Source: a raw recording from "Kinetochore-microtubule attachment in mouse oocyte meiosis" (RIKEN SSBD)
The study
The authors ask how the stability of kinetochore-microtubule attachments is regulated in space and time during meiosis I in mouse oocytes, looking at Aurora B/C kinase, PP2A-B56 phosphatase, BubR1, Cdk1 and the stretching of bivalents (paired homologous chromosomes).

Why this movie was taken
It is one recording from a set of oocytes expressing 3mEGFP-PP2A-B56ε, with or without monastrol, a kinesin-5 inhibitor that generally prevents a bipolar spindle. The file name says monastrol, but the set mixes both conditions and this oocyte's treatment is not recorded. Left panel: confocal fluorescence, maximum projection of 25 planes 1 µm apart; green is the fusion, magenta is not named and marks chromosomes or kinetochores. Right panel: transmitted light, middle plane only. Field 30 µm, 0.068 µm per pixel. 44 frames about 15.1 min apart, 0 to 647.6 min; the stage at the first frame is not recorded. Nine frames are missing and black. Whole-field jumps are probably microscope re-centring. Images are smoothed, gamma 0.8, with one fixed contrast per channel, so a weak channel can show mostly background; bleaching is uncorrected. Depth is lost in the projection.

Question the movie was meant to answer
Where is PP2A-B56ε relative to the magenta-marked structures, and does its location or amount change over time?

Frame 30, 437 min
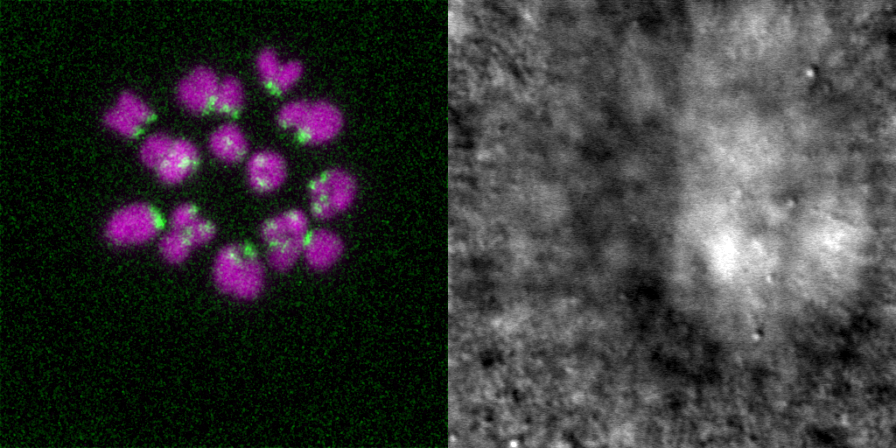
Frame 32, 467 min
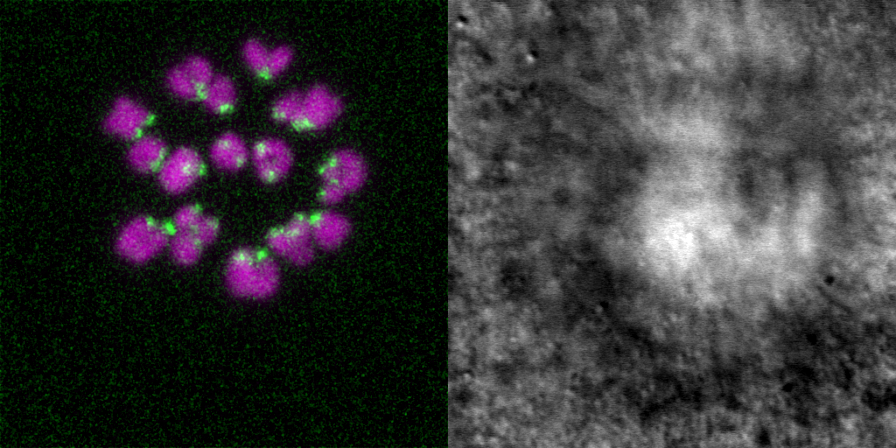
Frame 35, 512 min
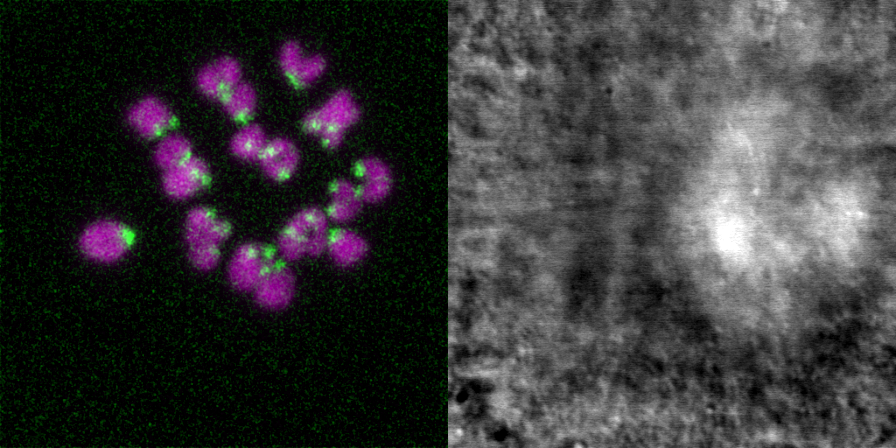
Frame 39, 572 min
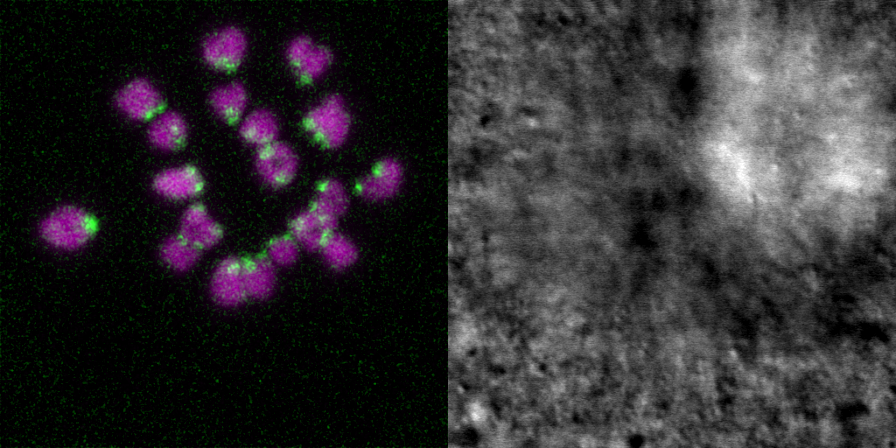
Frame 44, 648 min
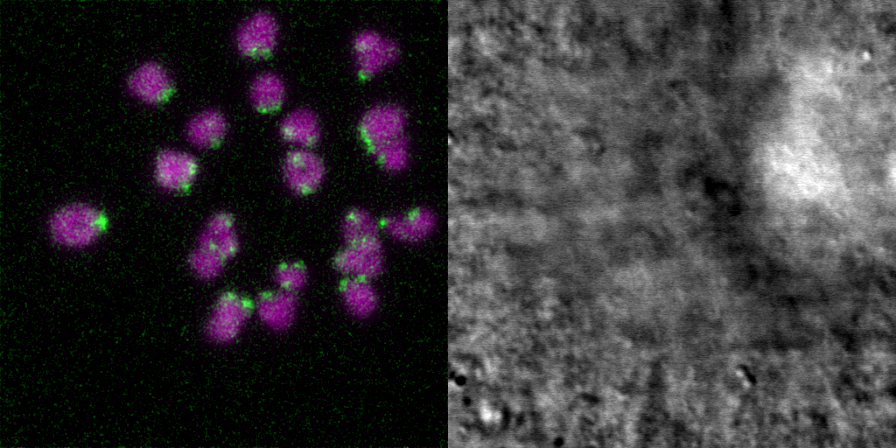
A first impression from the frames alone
One bivalent leaves the rosette in steps, with its PP2A-B56ε-marked end trailing. Seen: this bivalent separates from its neighbour between 467 and 512 min, pauses, then steps outward again by about 572 min and does not return. Its bright deposit faces the group throughout, and its chromatin is elongated roughly along the line of travel. Known: a kinetochore-led pull should put the kinetochore in front, whereas polar ejection forces act on chromosome arms. Inference: arm-directed push, or growth of a microtubule bundle still attached to the kinetochore, moves it outward. The fast-pause-fast pattern and its confinement at first to one bivalent suggest a local switch, such as a change of attachment or a released restraint, more than uniform spindle growth. Depth movement could exaggerate the steps.

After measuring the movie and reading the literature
One chromosome pair jumps outward, kinetochore end trailing
In one mouse egg cell whose chromosomes sit in a rosette, one paired chromosome jumped about 3 µm outward and stayed out with its phosphatase-marked end facing the centre, while a second made a similar jump and came back, which suggests an extreme case of ordinary in-and-out movement around a single spindle pole.

The tests that would show mechanism cannot be run here: there is no microtubule or pole label, no z stack, no chromokinesin perturbation, and this oocyte's treatment is unrecorded. What follows is one lasting event in one oocyte.

The bivalents form a rosette that never becomes a plate, with PP2A-B56ε deposits facing inward, as a single pole would give (inference). The lower-left bivalent sat 7.4-8.5 µm from the rest until 467 min, reached 10.7 µm by 482 and 11.6 by 497, stayed at 11.1-11.7 until 557, and reached 13.4 at 572 min. Its radial steps of 2.1 and 2.4 µm exceed the peer maxima of 0.4 and 0.8 in the same intervals. Only 1 of 245 pooled peer steps exceeds 2 µm. Drift is excluded; depth tilt is disfavoured, not excluded.

Three measurements narrow the first reading. First, the jump is not confined to one bivalent: the upper-left one moved 2.0 µm outward at 542-557 min and 1.6 µm back by 572. My earlier comparison had missed it. Second, the rosette expands, and relative distance is 1.91 at frame 34 and 1.83 at frame 44, so only the first departure is a lasting relative change; inward steps up to 1 µm also occur. Third, the inward-facing deposit, present in 11 of 11 frames, is ordinary: peers have a median deviation of 9 degrees. It argues against a kinetochore-led outward pull but does not say which force pushes.

The simplest account is arm-directed push balanced by a kinetochore link to the central pole, with this bivalent at the extreme. A peer that jumps and returns fits such a balance. Two green foci come closer together around departure and the deposit is the brightest spot. But close foci occur in about 40% of two-focus peer segments, the channel clips, and by summed green the bivalent is not always first. I do not treat either as a cause.

No other movie repeats it (0 of 3). L3 holds bivalents already isolated whose gap mostly shrinks; L8 and L2 look bipolar.

The source abstract does not mention ejection; the full paper was unavailable. Outward arm force against kinetochore force in monopolar cells is established in mitosis (PMC4742958; PMC9101661) and suggested for the outer spindle of KIF11-insufficient oocytes (PMC12457643). What remains new is one lasting and one reversible jump in one oocyte.

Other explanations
1. Depth rotation or projection: disfavoured by the near-constant deposit offset and the start near the projected edge, but no z stack is available; about 12%. 2. Pull toward a second pole or MTOC beyond it: the deposit never faces outward in frames 33-44 (0 of 11) and no chromosome gathers outside, but MTOCs are unlabelled; about 8%. 3. Detached kinetochore with passive drift or arm push: inward deposit does not rule it out, since arm push could also orient a free bivalent; about 15%. 4. Uniform spindle growth: rejected for the first jump (peer maximum 0.38 µm), but it explains most net gain from frame 34 to 44 (relative distance 1.91, then 1.83). 5. Drift or re-centring: rejected, since internal distances and peer alignment show the step.

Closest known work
NEAREST: PMC4742958 (opened). In monastrol-treated monopolar HeLa cells, depleting Kid or NuSAP reduces centromere oscillation, and it cites earlier work in which arms of mono-oriented chromosomes are ejected once cut free. Same: a one-pole geometry with outward arm force against poleward kinetochore force. Differs: mitosis, 15 s imaging over 10 min, no PP2A, no lasting departure of a bivalent. LEFT AS NEW: one lasting departure and one reversible jump, seen in one mouse oocyte with PP2A-B56ε marked. Others: PMC9101661 (opened), review of forces setting chromosome-to-pole distance in monopolar spindles. PMC12457643 (opened), monastrol and KIF11-insufficient mouse oocytes, suggests stronger polar ejection force in the outer spindle; no single-bivalent jump in passages read. PMC7253481 (opened), monastrol oocytes, Prc1 focus; lists a paper titled as showing syntelic orientation after monastrol in mouse oocytes (not opened). PMC7363986 (opened), summarises Yoshida 2015.

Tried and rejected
First peer comparison: its gate dropped the upper-left bivalent and gave a peer maximum of 0.37 µm for frames 37-38; corrected to 2.01. Stage drift: excluded by peer alignment. Shared expansion: rejected for the first jump, accepted for most later net gain. Foci convergence as an attachment change: not diagnostic against peers. Deposit orientation as special to the outlier: rejected. Brightness: clipped and overlapping, and ranks only 1-5 per segment, so not used as cause. Pole fit from deposit axes: fitted point wanders several µm, qualitative only. Right-hand bivalent: 8.2-9.4 µm in frames 36-44, no comparable departure. Gap survey of other movies includes anaphase and debris, not counted. All ten searches used; none returned a single-bivalent jump in monopolar mouse oocytes.

